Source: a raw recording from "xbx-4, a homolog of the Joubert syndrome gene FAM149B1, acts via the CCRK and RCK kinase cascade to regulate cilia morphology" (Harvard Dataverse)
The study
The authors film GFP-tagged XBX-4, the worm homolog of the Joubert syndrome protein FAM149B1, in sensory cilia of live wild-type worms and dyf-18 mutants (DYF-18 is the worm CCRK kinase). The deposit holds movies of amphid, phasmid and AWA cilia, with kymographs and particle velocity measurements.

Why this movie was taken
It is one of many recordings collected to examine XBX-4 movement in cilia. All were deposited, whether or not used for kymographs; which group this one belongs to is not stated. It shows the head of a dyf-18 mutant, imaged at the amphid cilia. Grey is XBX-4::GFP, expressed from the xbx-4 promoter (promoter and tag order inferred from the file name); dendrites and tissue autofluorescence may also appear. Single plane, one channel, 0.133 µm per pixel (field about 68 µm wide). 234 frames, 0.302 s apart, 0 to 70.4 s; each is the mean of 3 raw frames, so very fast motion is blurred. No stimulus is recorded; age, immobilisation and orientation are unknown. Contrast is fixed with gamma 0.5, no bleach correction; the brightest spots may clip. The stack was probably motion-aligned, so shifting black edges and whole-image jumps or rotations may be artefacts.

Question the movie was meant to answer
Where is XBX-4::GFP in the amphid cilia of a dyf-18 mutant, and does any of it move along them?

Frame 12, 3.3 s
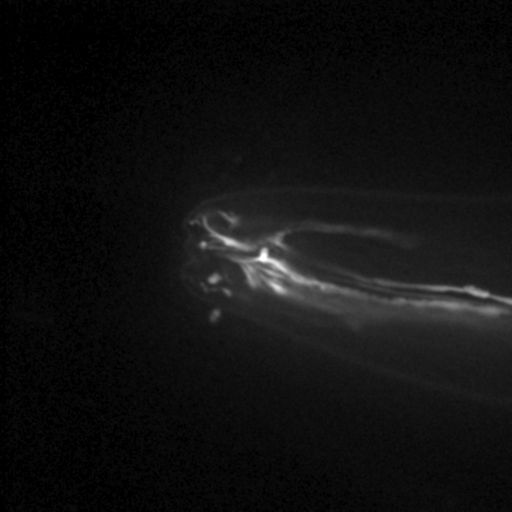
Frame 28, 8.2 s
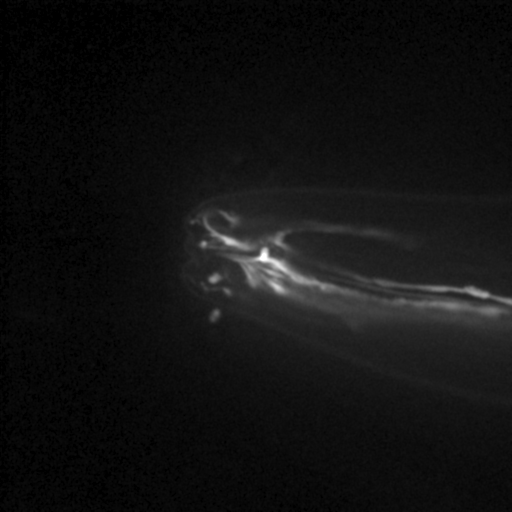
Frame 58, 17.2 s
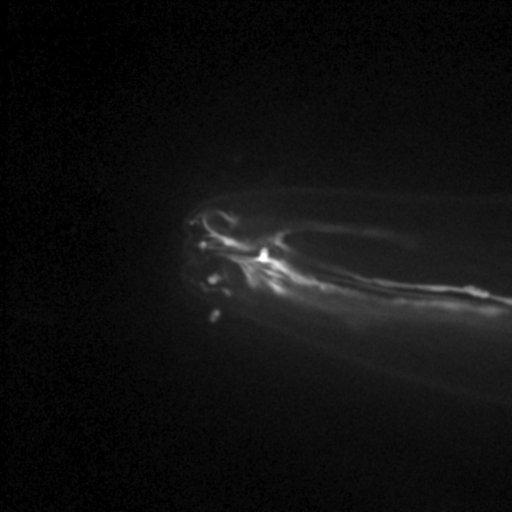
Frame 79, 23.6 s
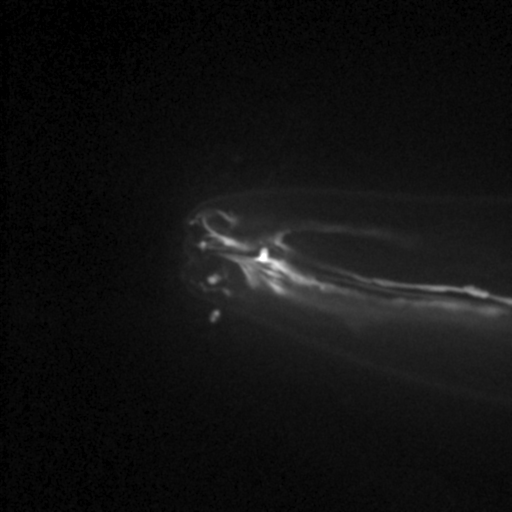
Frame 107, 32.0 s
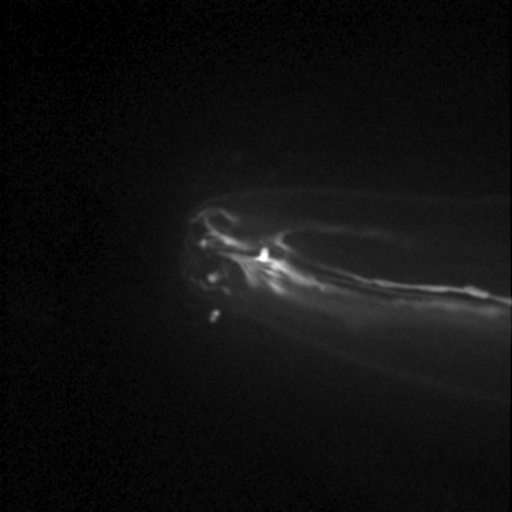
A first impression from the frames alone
Slow, faint base-to-tip movement of XBX-4::GFP over a large standing pool. The notes measured brightenings only a few per cent above the pool advancing from base to tip at about 0.1-0.35 µm/s in several processes that point different ways. The clearest ran along the lower cilium from about 47.5 to 61 s at 0.2 µm/s and kept its pace through a focal jump at 51.6 s. This is well below the roughly 0.7 µm/s of wild-type middle-segment IFT in other work. XBX-4 may ride trains intermittently, ride slowed trains, or use another outward process such as drift with the membrane or matrix. The note-based wild-type recordings also gave only weak forward movement, near 0.2-0.3 µm/s in one, so slowness may belong to XBX-4 rather than to loss of DYF-18. The movement is too faint to see by eye in the contact sheets.

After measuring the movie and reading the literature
Slow outward cilium traffic in one mutant worm
In one of four kinase-mutant worms examined, faint patches of a cilium protein crept from base to tip at about 0.2 micrometres per second in two groups of sensory processes, but too few worms moved measurably to say whether the mutation makes the movement slow.

Two things could not be tested: whether the movement is IFT (no motor marker, no fixed or free-GFP control) and whether loss of DYF-18 causes its slowness (one clear animal).

In this dyf-18 worm most XBX-4::GFP stands still while a small fraction moves outward. After local removal of shift and focus changes, kymographs show successive streaks from the fan towards the channel and along the upper process towards the nose, and residual images show patches sliding along the fan. Slow forward excess occurs in 10 of 10 time blocks on the fan, lower and upper paths (p about 0.001 each, optimistic because streaks outlast blocks). Fan and lower paths share their distal part, so I count two separate streams. The signal survives without registration or focus correction and fades beside the fan and lower cilium.

Several measurements go the other way. In 34-64 s alone, only the fan's excess is significant; the upper is absent. Fourier power shows no bias in the upper process (1.03). Dendrites carry a small forward excess (0.014-0.019; 0.050 in one late segment, at the fast grid edge). Event counts did not separate directions. The nose curl is not established. The named late event is visible but changes pace.

Speed is about 0.2 µm/s (0.15-0.25) in the first 31 s. Injected 0.7 µm/s particles at 8% contrast were read correctly, at 4% mostly not, so a faint fast component remains possible. Frame averaging cannot create slow streaks, and there is no projection.

The slow form appears in 1 of 4 dyf-18 and 0 of 2 wild-type movies. Mutant 110 reads 0.4 µm/s on one path and wild type 139 reads 0.4-0.85, neither surviving correction; wild type 132 shows none; mutants 121 and 126 are spoilt by jumps or blur. Slowness as a fixed property of XBX-4 is therefore weakened, not refuted.

The best reading is IFT-linked transport of a minor fraction, slow in this animal, about 55%. Anaesthesia or health, a kinase effect, proximal kinesin-II crawl and non-IFT drift remain open. The nearest paper I opened shows kinesin-II crawling at 100-350 nm/s across the transition zone; what is left beyond it is only the same kind of slow movement for XBX-4 in one mutant animal. The source paper could not be read, but its deposit contains XBX-4 kymographs and particle velocities, so even this may be in print. The decisive test is two-colour imaging with an IFT-B marker in several matched wild-type and dyf-18 worms.

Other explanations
The first two are possible causes of the best explanation, so these figures overlap.
1. Whole-animal slowing of ordinary IFT (anaesthetic, temperature, health): about 30%. For: other dyf-18 animal faster; immobilisation unknown. Against: nothing measured; untested.
2. dyf-18-specific slowing of kinesin-2 trains: about 15%. For: titles only, Burghoorn 2007 (dyf-5 reduces kinesin-2 speed) and Yi 2018 (MAK and CCRK regulate kinesin-2 motility), seen in a check. Against: 1 of 4 mutants; dyf-18_110 at 0.4 on one path.
3. Non-IFT outward movement (membrane or matrix drift, slow motor): about 20%. For: slow, broad, variable-pace patches. Against: similar speed in two separate streams, successive discrete streaks.
4. Proximal/transition-zone crawl of kinesin-II, 100-350 nm/s (PMC11043347): about 15%. For: speeds match. Against: streaks extend to 2-7 µm along the paths; but the true ciliary base is unmarked.
5. Alignment, focus or sliding of crossing fibres: about 10% for fan/lower, about 25% for the upper process. Against: residual nose shift SD about 0.2 px in y and 0.04 px in x over frames 1-210, one-way streaks up to 22 px, survival without registration or focus terms. For: upper streaks lie at a bend, fade in the second half, and its shifted lines are not clean.

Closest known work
Nearest opened: PMC11043347, single-molecule IFT entry in C. elegans phasmid cilia: kinesin-II goes from about 100 to 350 nm/s across the transition zone, then faster; its apparent speed is lowered by detaching and rebinding. Same: slow outward movement, and a way a passenger can look slower than its train. Differs: amphid cilia, XBX-4, dyf-18, bulk fluorescence. Left as new beyond it: only that faint XBX-4::GFP patches moved at about 0.2 µm/s in one dyf-18 animal, which the unread source paper may already contain.
PMC8692433 (source; not openable): record shows XBX-4 particle velocities exist; values unseen.
PMC1855366 (Burghoorn 2007; not openable; title): dyf-5 mutation reduces kinesin-2 speed. Same pathway; different gene and cargo.
Yi 2018 Traffic (title only): MAK and CCRK kinases regulate kinesin-2 motility in C. elegans cilia; closest genotype, numbers unseen.
PMC12086560 (Mul 2025; not openable; described in PMC12237634, opened): DYF-5 affects train turnaround.
PMC9391949 (opened): XBX-4 regulates DYF-18; no speeds in the passages read.
PMC13126320 (opened): xbx-4 behaviour; no XBX-4 movement in the passages read.
PMC3555793 (opened): mammalian IFT about 0.4 µm/s, raised by MOK but not MRK knockdown; different cells.
PMC11217292 (opened): dyf-5 suppresses a hyperactive OSM-3 phenotype; no XBX-4. PMC10281263 (opened): interview, citation only.

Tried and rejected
Tile-wise 2D flow maps: in the main movie arrows converge along the fan and upper process, but in other movies blank areas also showed arrows (residual alignment motion), so not used as evidence there. Greedy line-event counting: forward and backward counts similar, also on blank lines, dominated by jump artefacts; only slow-line top scores differed (fan 1.98 vs 0.70, lower 1.41 vs 0.79, upper 1.63 vs 1.06). First registration routine failed and was replaced. Fast component in main: no significant excess (p 0.13-0.68). Retrograde movement: none resolved. dyf-18_121 and dyf-18_126 kymographs judged uninformative.
Raw-data handling: single plane, so no projection. Averaging 3 raw frames (0.3 s) blurs 0.7 µm/s motion by only about 0.2 µm and cannot turn it into 0.2 µm/s streaks. Gamma was undone by squaring; about 27 pixels clip at the bright base spot, close to the start of the lower path but not along the streaks. The last 20 frames were left out because of the jump. The authors' alignment could leave sub-pixel drift, tested by repeating without and with registration, not by access to unaligned data.

